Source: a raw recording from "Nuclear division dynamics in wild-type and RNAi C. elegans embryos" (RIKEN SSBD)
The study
A collection of 3D time-lapse recordings of early C. elegans embryos, either wild type or with one gene silenced by RNAi, made to measure nuclear division dynamics. This is one of the wild-type (N2) recordings, with no gene silenced. Nobody chose it for what it shows, so it may be uneventful.

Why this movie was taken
It provides an untreated embryo for the collection. Imaging is label-free DIC, so there is no fluorescent marker; contrast comes from optical differences within the embryo, and shading is not a measure of any molecule. The six panels are six focal planes of the same embryo, 3.5 µm apart, in reading order; a nucleus can pass from one panel to the next, and the same object may appear in neighbouring panels. Scale 0.158 µm per pixel. There are 180 frames, 40 s apart, from 0 to 119.3 min of recording; time since fertilisation is not recorded. Anterior is not marked. Each frame was shrunk and divided by its median brightness, so overall brightness changes cannot be interpreted. In this copy 24 frames are missing and black; these gaps are not biological events. Material between planes is not sampled.

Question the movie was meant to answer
When and where do nuclei divide in an untreated early embryo, and how do their number, position and size change over time?

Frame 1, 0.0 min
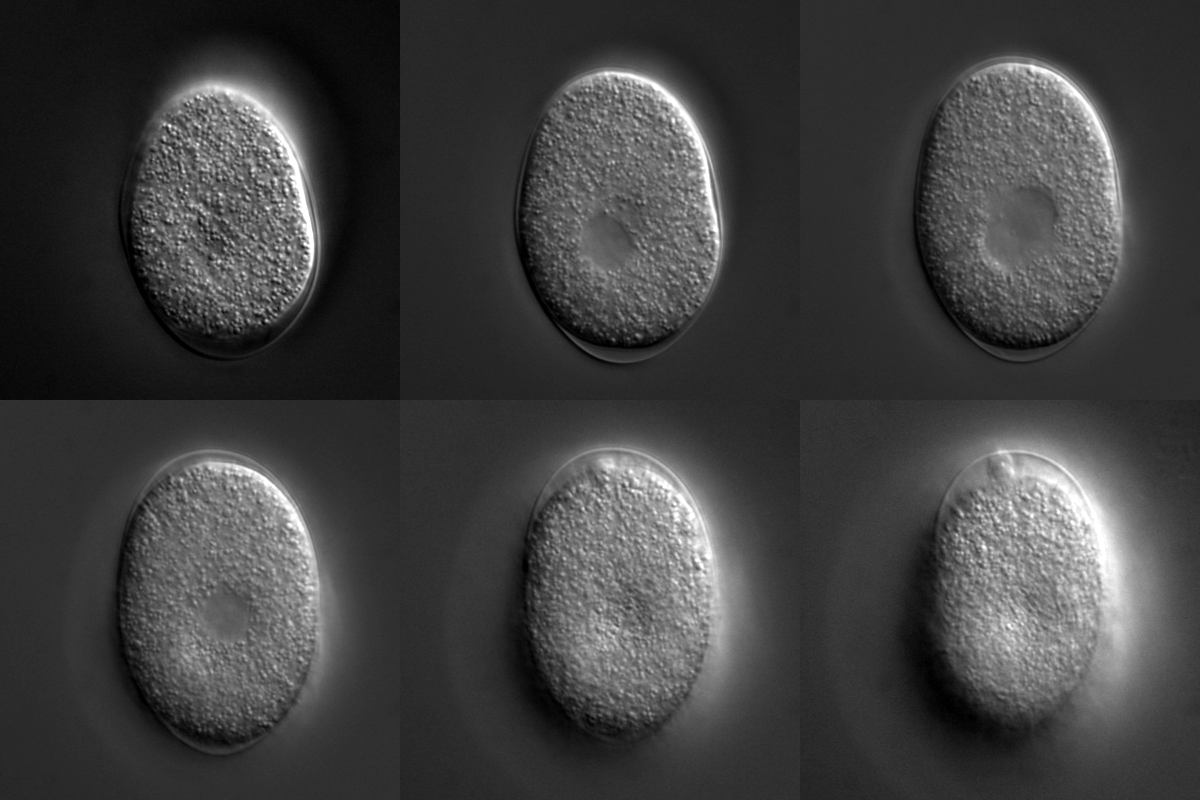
This is a one-cell *C. elegans* embryo, a zygote inside its eggshell, apparently shortly before its first division. Yolk and lipid granules roughen the cytoplasm, while nuclei and spindles exclude them and so stand out as smooth areas in DIC. In wild-type zygotes, the sperm's centrosomes help establish the anterior-posterior axis. The oocyte pronucleus migrates to meet the sperm pronucleus in the posterior half, and microtubule pulling forces carry the pair to the centre and turn it. PAR-dependent cortical forces then shift the spindle posteriorly, giving a larger AB and a smaller P1 cell, whose descendants divide on different schedules. This untreated recording provides the reference for when and where those nuclei divide.

Here the cell is undivided, with no furrow. One large granule-free region lies slightly off the middle and spans three adjacent planes, largest in the third. Its uneven, somewhat lobed outline suggests two pronuclei that have met and are centring, although I cannot resolve two separate envelopes, and an early spindle forming after envelope breakdown remains possible. A small body between the embryo and eggshell at one end is probably a polar body. It usually marks the anterior, which would place the nuclear region slightly toward the posterior.

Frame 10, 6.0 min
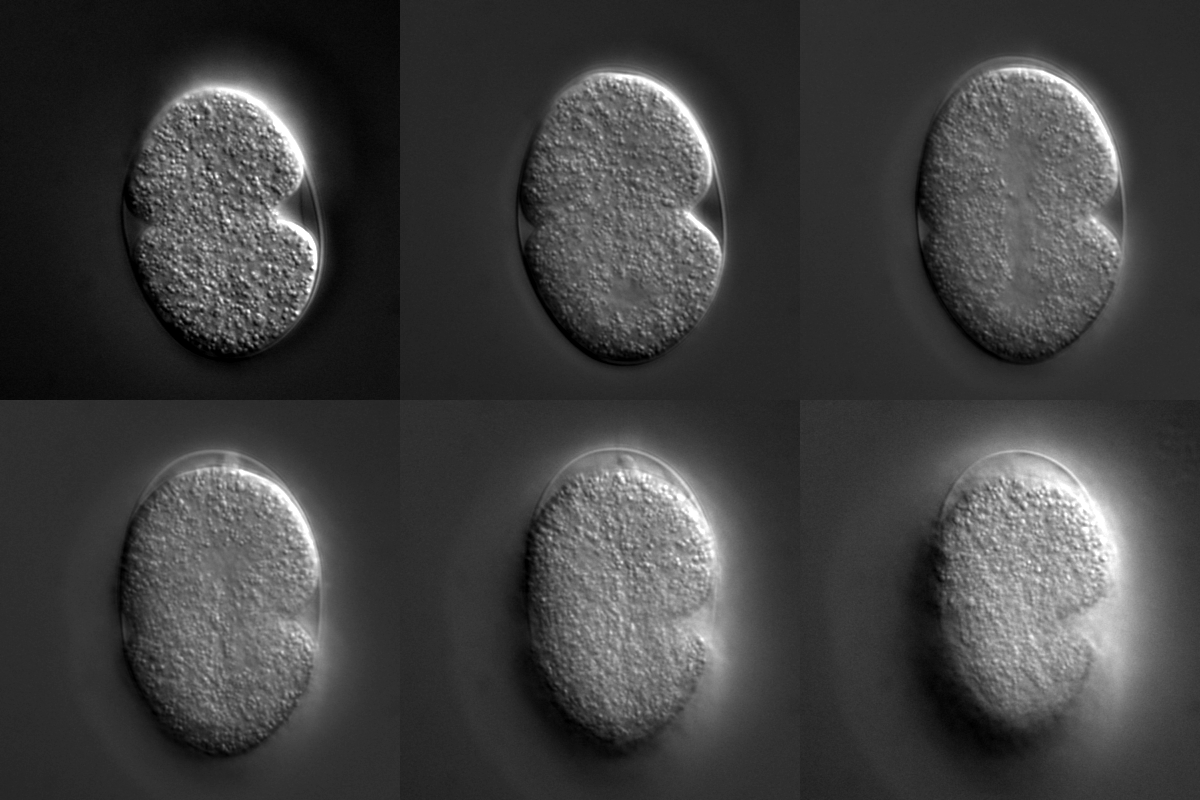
The zygote has gone through its first mitosis and is now in cytokinesis. The nuclear region first moved to the cell's middle by 1.3 min, then lost its sharp edge between about 2.0 and 2.7 min. This supports centring pronuclei at the start, rather than an early spindle, followed by envelope breakdown. By 5.3 min a long granule-poor spindle lies along the long axis, with broad clear zones near its ends where the asters probably exclude yolk granules. Anaphase has therefore probably pulled the chromosomes apart, although I cannot resolve them.

The furrow appeared on one side by 5.3 min and now cuts in from both, deeper on that first side. Such lopsided ingression is normal in *C. elegans*, where anillin and septins organise the actomyosin ring unevenly. The cells are still connected. The furrow lies only slightly toward the presumed posterior, so the AB/P1 size difference is not yet clear. The dividing cell has also lengthened, closing the gap at that pole.

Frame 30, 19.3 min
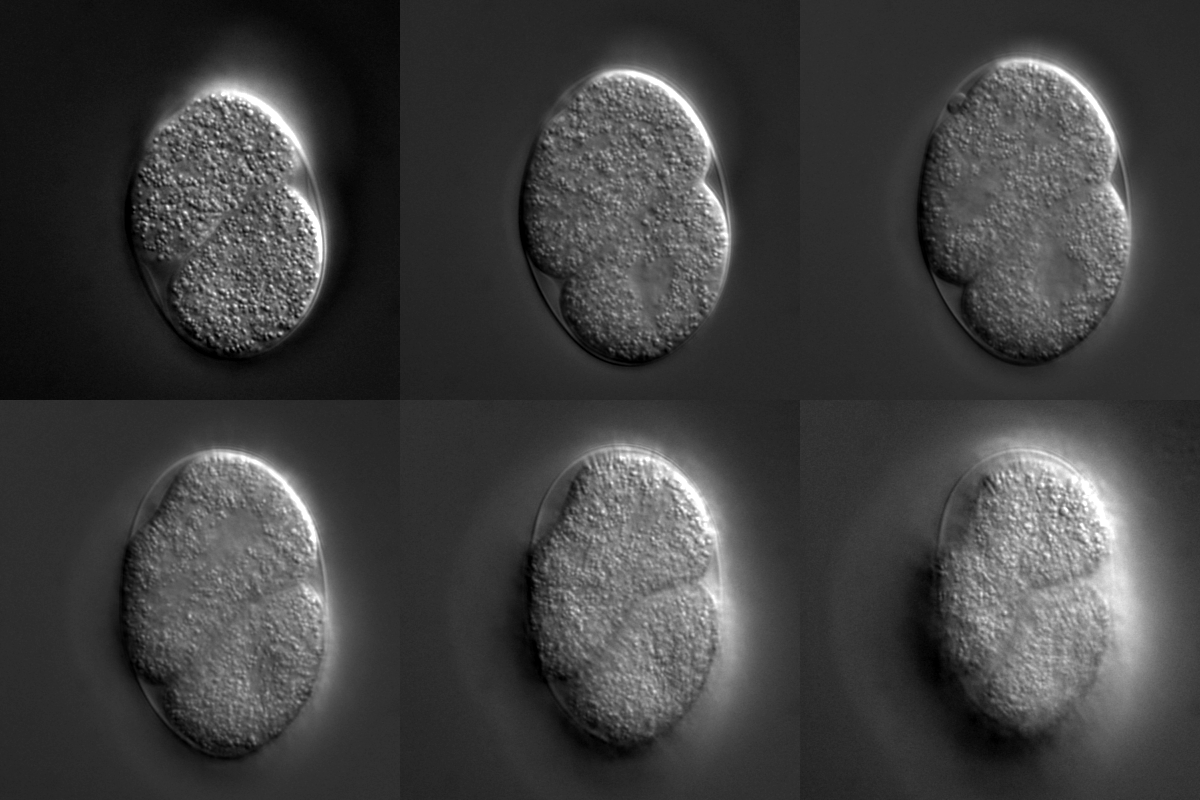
The embryo has completed its first division and entered the second round, with AB ahead of P1. A continuous boundary crossed it by 8.0 min, and the cell at the polar-body end is now clearly larger, supporting AB there and P1 at the posterior. Both nuclei reformed and swelled into smooth discs by 14.7 min, as envelopes reassemble and import resumes. P1's nucleus then shifted toward AB, consistent with the centration and rotation of its centrosome-nucleus complex known from other work.

AB's nuclear outline became irregular by 17.3 min while P1's stayed round. By 19.3 min AB has two separate clear zones, probably spindle poles in anaphase, and P1's clear area has elongated and lost its crisp edge, suggesting recent envelope breakdown. AB's head start fits its larger size and PAR-dependent enrichment of mitotic activators. Between these times the boundary tilted sharply, probably as AB's elongating transverse spindle skewed inside the eggshell, the move that normally sets the dorsal-ventral axis. AB has not yet been cut in two.

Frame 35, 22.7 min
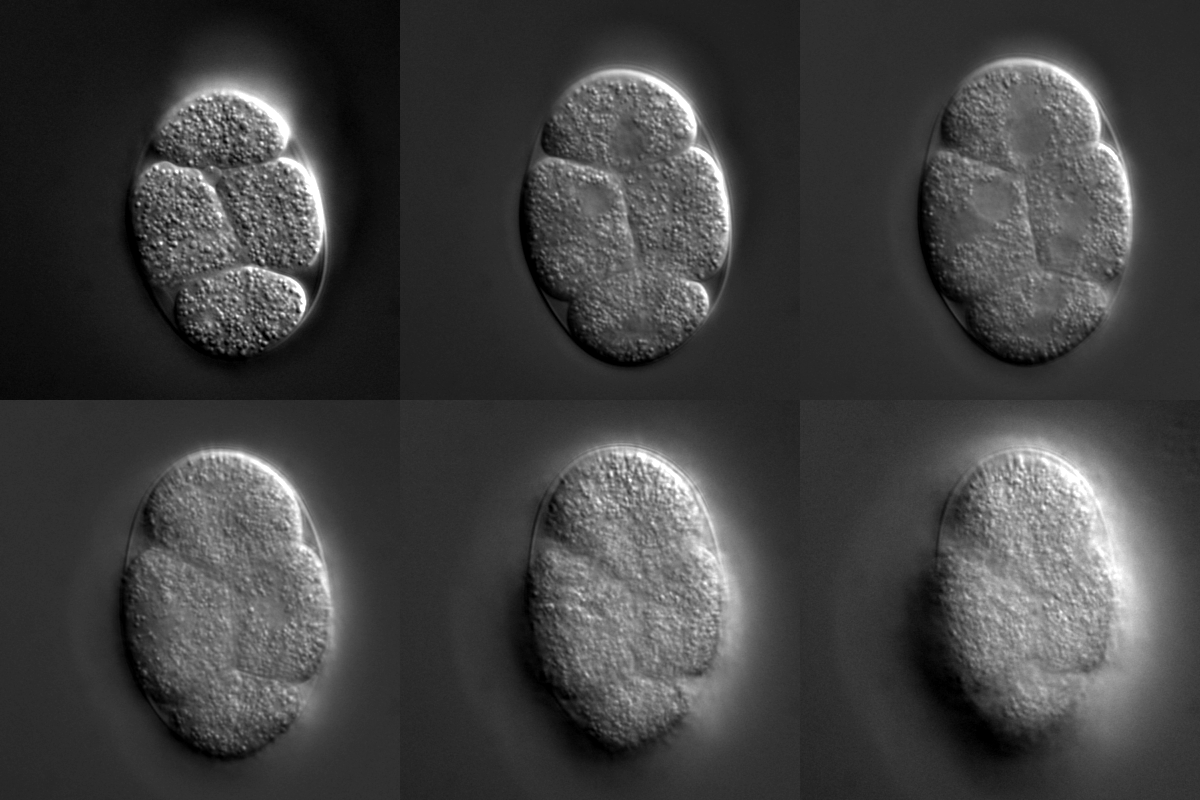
The embryo has gone from two cells to four, with AB cleaving first and P1 following about 1 to 2 min later. AB's furrow was deep by 20.0 min and separated ABa from ABp in most planes by 21.3 min. Meanwhile P1's long granule-poor spindle region lay roughly along the embryo's long axis. P1 was notched by 21.3 min, and by 22.7 min a boundary separates EMS from a smaller P2 at the posterior pole, consistent with PAR-dependent posterior spindle displacement.

The skew of AB's division has resolved into the typical rhomboid arrangement: ABa anterior, P2 posterior, and ABp opposite EMS, which marks dorsal and ventral. ABp touches P2 while ABa does not; in other work this contact lets P2 signal to ABp through Notch, making the AB sisters different.

ABa and ABp already have smooth, rounded nuclei, so envelopes have reassembled. EMS and P2 show only small, poorly bounded clear areas near their new boundary, probably nuclei just re-forming.

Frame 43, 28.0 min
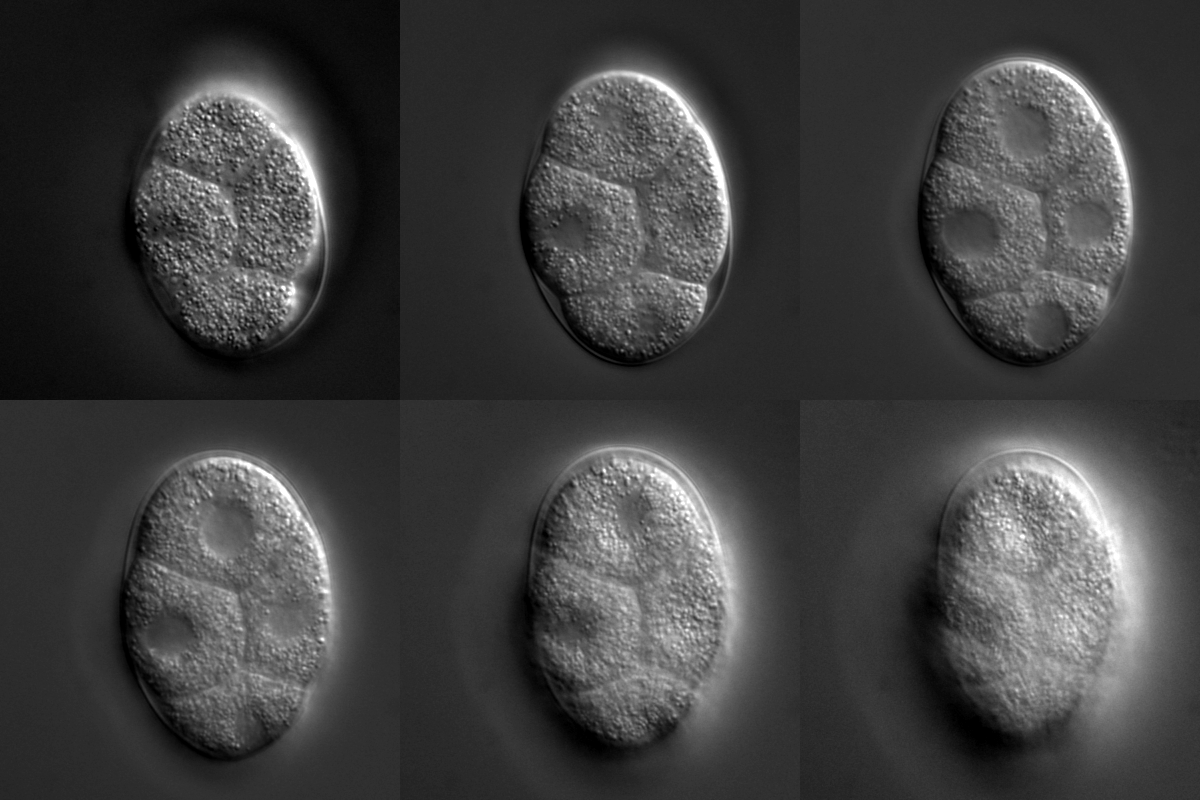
The embryo is in interphase of the four-cell stage: it divides no further here but rebuilds its nuclei and tightens its cell contacts. The small clear areas in EMS and P2 have become round, sharply bounded nuclei, supporting the earlier reading that they were re-forming. EMS's was distinct by about 24.7 min. All four nuclei swell, probably through envelope growth and protein import as DNA replication proceeds. The ABa and ABp nuclei now span several planes, while P2's is the smallest, fitting its small cytoplasm and later start.

The EMS and P2 nuclei have moved away from their shared boundary, and ABp's from near ABa toward mid-cell, probably by microtubule-based centring. Meanwhile the rounded cells flatten together: the notch between ABa and EMS fills gradually by about 27.3 min, though a gap persists beside P2. Falling cortical tension after cytokinesis, with cadherin-based adhesion, probably drives this. The crisp nuclear outlines show no sign of envelope breakdown yet.

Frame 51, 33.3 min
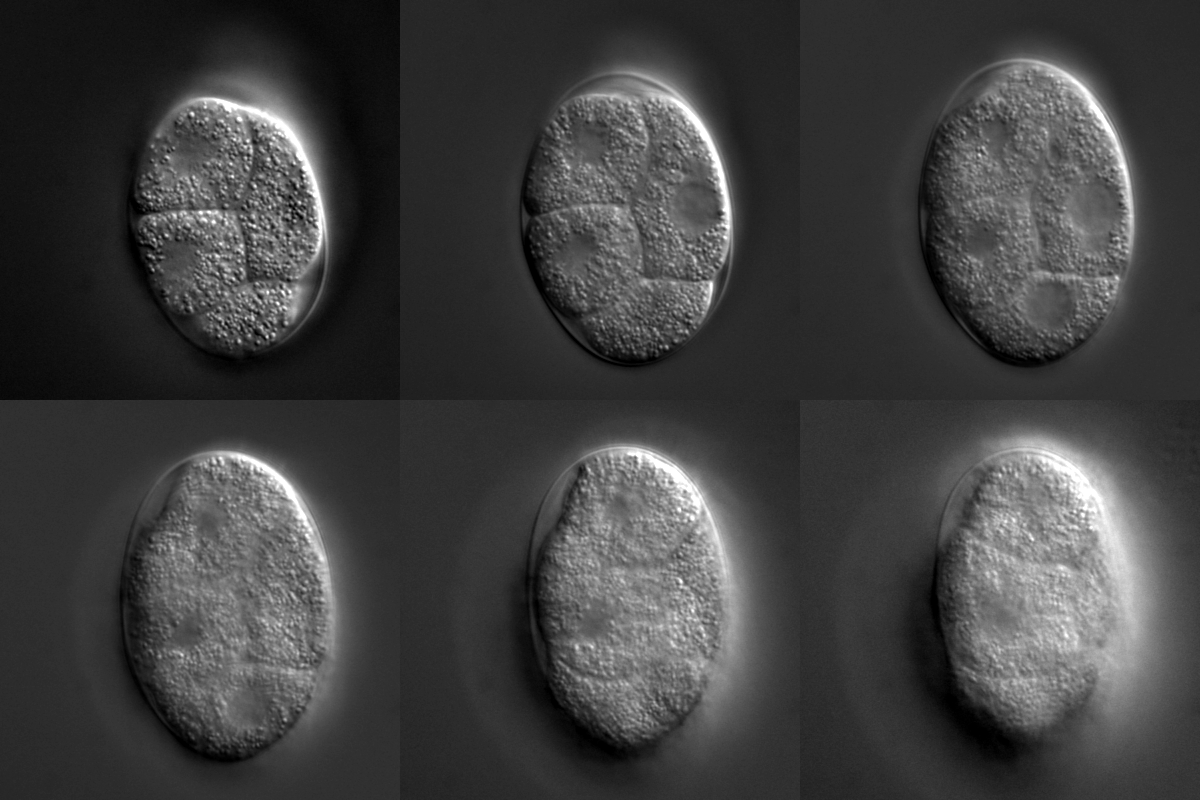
The two AB daughters enter the third round of division together, while EMS and P2 remain in interphase or prophase. The ABa and ABp nuclei were crisp at 28.7 min, but by 31.3 min had become smaller, ill-defined clear areas, so their envelopes broke down in between. EMS and P2 keep round, bounded nuclei, consistent with the AB lineage's faster cycle. P2's nucleus has moved toward EMS.

By 33.3 min ABa and ABp each show clear zones in both shallow and deep planes, with granular cytoplasm at mid-depth. Each spindle has therefore probably elongated through the depth of the embryo, the left-right axis, and reached anaphase. A furrow would lie nearly in the focal plane, so I cannot tell whether cleavage is complete.

The deep clear zones lie slightly more anterior, and ABa has left the anterior shell in shallow planes while approaching it in deep ones. This suggests the chiral skew that, in other work, depends on actomyosin flows and establishes left-right asymmetry.

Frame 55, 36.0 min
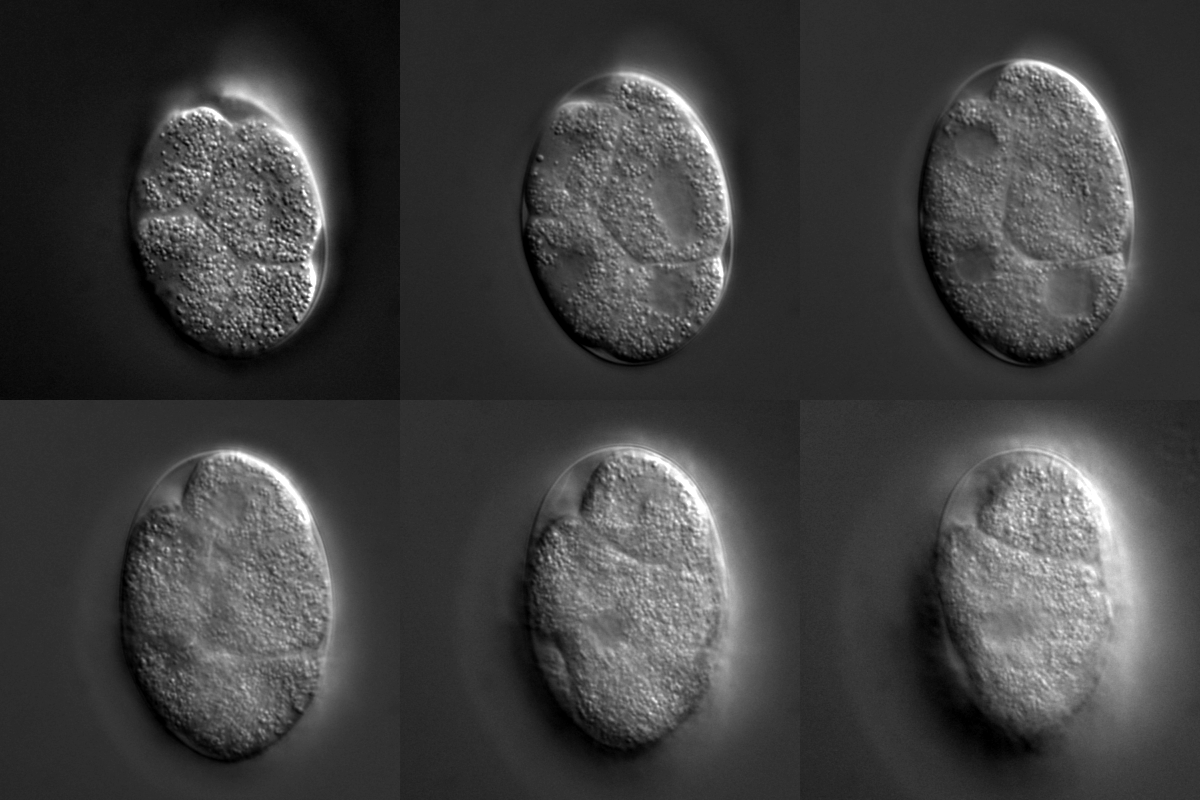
The AB daughters complete their third-round divisions, making a probable six-cell embryo, while EMS and P2 lag. By 34.7 min a furrow notch and sharp boundary set off the deep anterior cell. By 36.0 min rounder, smooth areas in the shallow-to-middle ABa and ABp daughters suggest their nuclei are re-forming. The deep nuclei are faint, and I cannot see ABp's whole cleavage plane.

The skew persists: the deep ABa daughter fills the anterior pole while its shallow sister lies further back toward dorsal. If the planes run downward and the image is not mirrored, deep is left, so this matches the normal handedness with ABal ahead of ABar. The EMS boundary bulges toward the AB cells, probably as EMS stiffens and rounds for mitosis.

EMS's clear area has enlarged and stretched roughly anterior-posterior, suggesting prophase to early mitosis, with an axis that in other work depends on Wnt and Src signals from P2. P2's nuclear area has become angular, perhaps in late prophase, but neither cell has a furrow.

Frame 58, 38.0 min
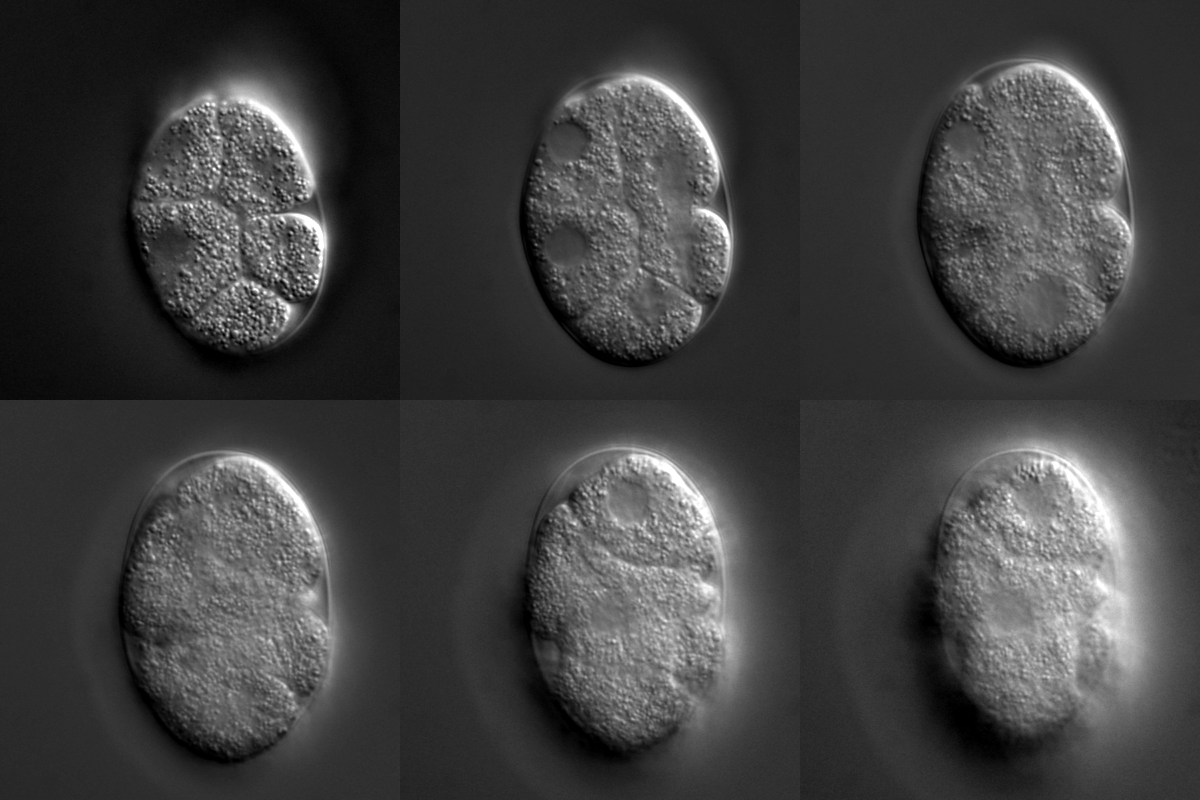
The embryo has become a probable seven-cell embryo, with EMS dividing into an anterior MS and a posterior E cell, the latter next to P2. EMS was notched on its ventral side by 37.3 min. By 38.0 min a continuous boundary separates its daughters in the shallowest plane, but deeper a smooth, granule-poor bridge remains, so cytokinesis may be unfinished there. This speed suggests that the stretched area at 36.0 min was already a spindle, not a prophase nucleus. The anterior-posterior axis places E against P2, whose Wnt signal, in other work, specifies E as the gut founder.

The four AB granddaughters have returned to interphase: both shallow nuclei and the deep anterior one are now round and crisp, with the deep ABp daughter's still faint. Their surfaces have flattened together, reducing the anterior-dorsal gaps.

P2's clear region has grown and its edge has blurred, probably at or near envelope breakdown. P2 has no furrow and remains the last to divide.

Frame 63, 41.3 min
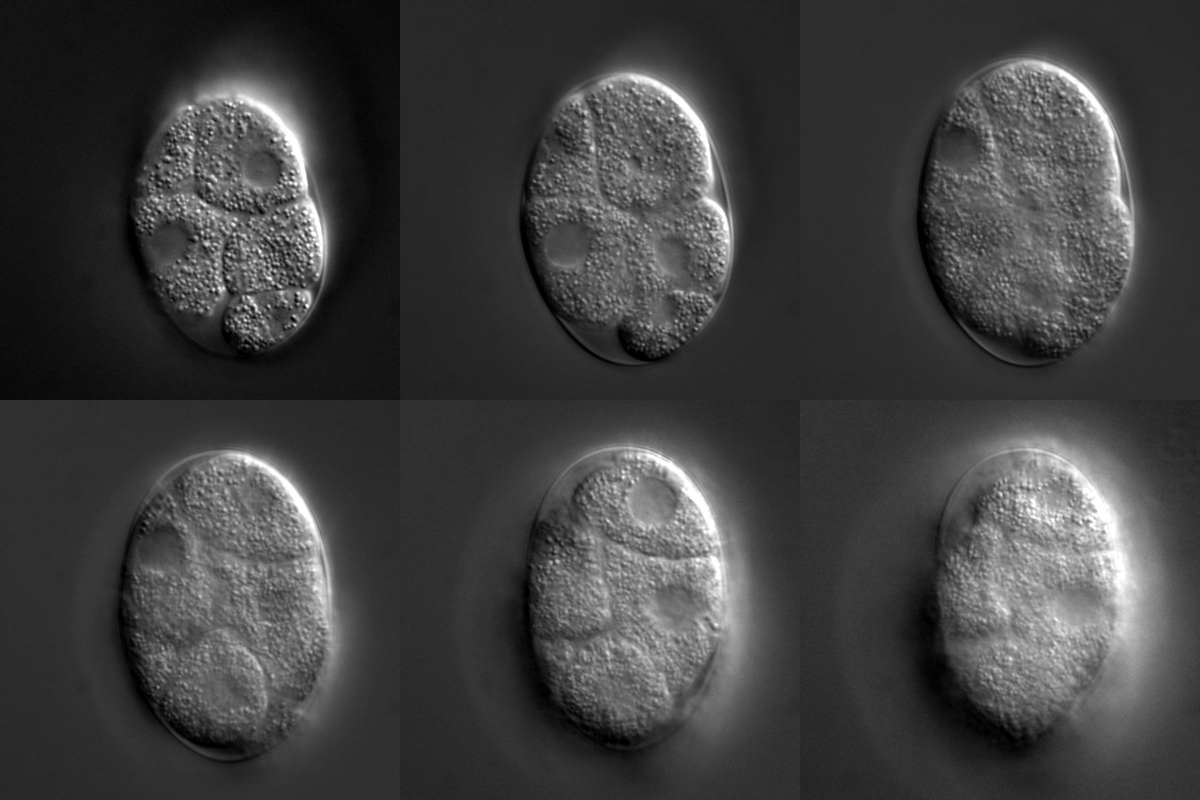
EMS finishes dividing while P2 goes through its own mitosis, taking the embryo from seven cells toward eight. MS and E now have a full boundary between them and round, bounded nuclei, so the bridge seen at 38.0 min has probably closed and both cells are in interphase. ABpl's nucleus, faint before, is now distinct.

P2's clear area was broad and blurred at 38.7 to 39.3 min and flattened by 40.0 min. Its roundness alone does not show an intact envelope, and AB took about 3 min from losing its nuclear outline to a deep furrow, so P2's envelope had probably broken down by about 38 to 39 min. By 41.3 min a large rounded cell with a clear zone lies deep, a smaller cell part with a faint clear zone lies shallower near E, and a posterior gap has opened. This suggests P2 in late mitosis or cytokinesis, forming C and the smaller germline cell P3, but I cannot see a complete cleavage plane.

The other nuclei shift together: MS becomes shallower, ABar deeper, ABpl more ventral. This suggests a partial roll about the long axis, though ABpl's own chiral movement, known from other work, may contribute.

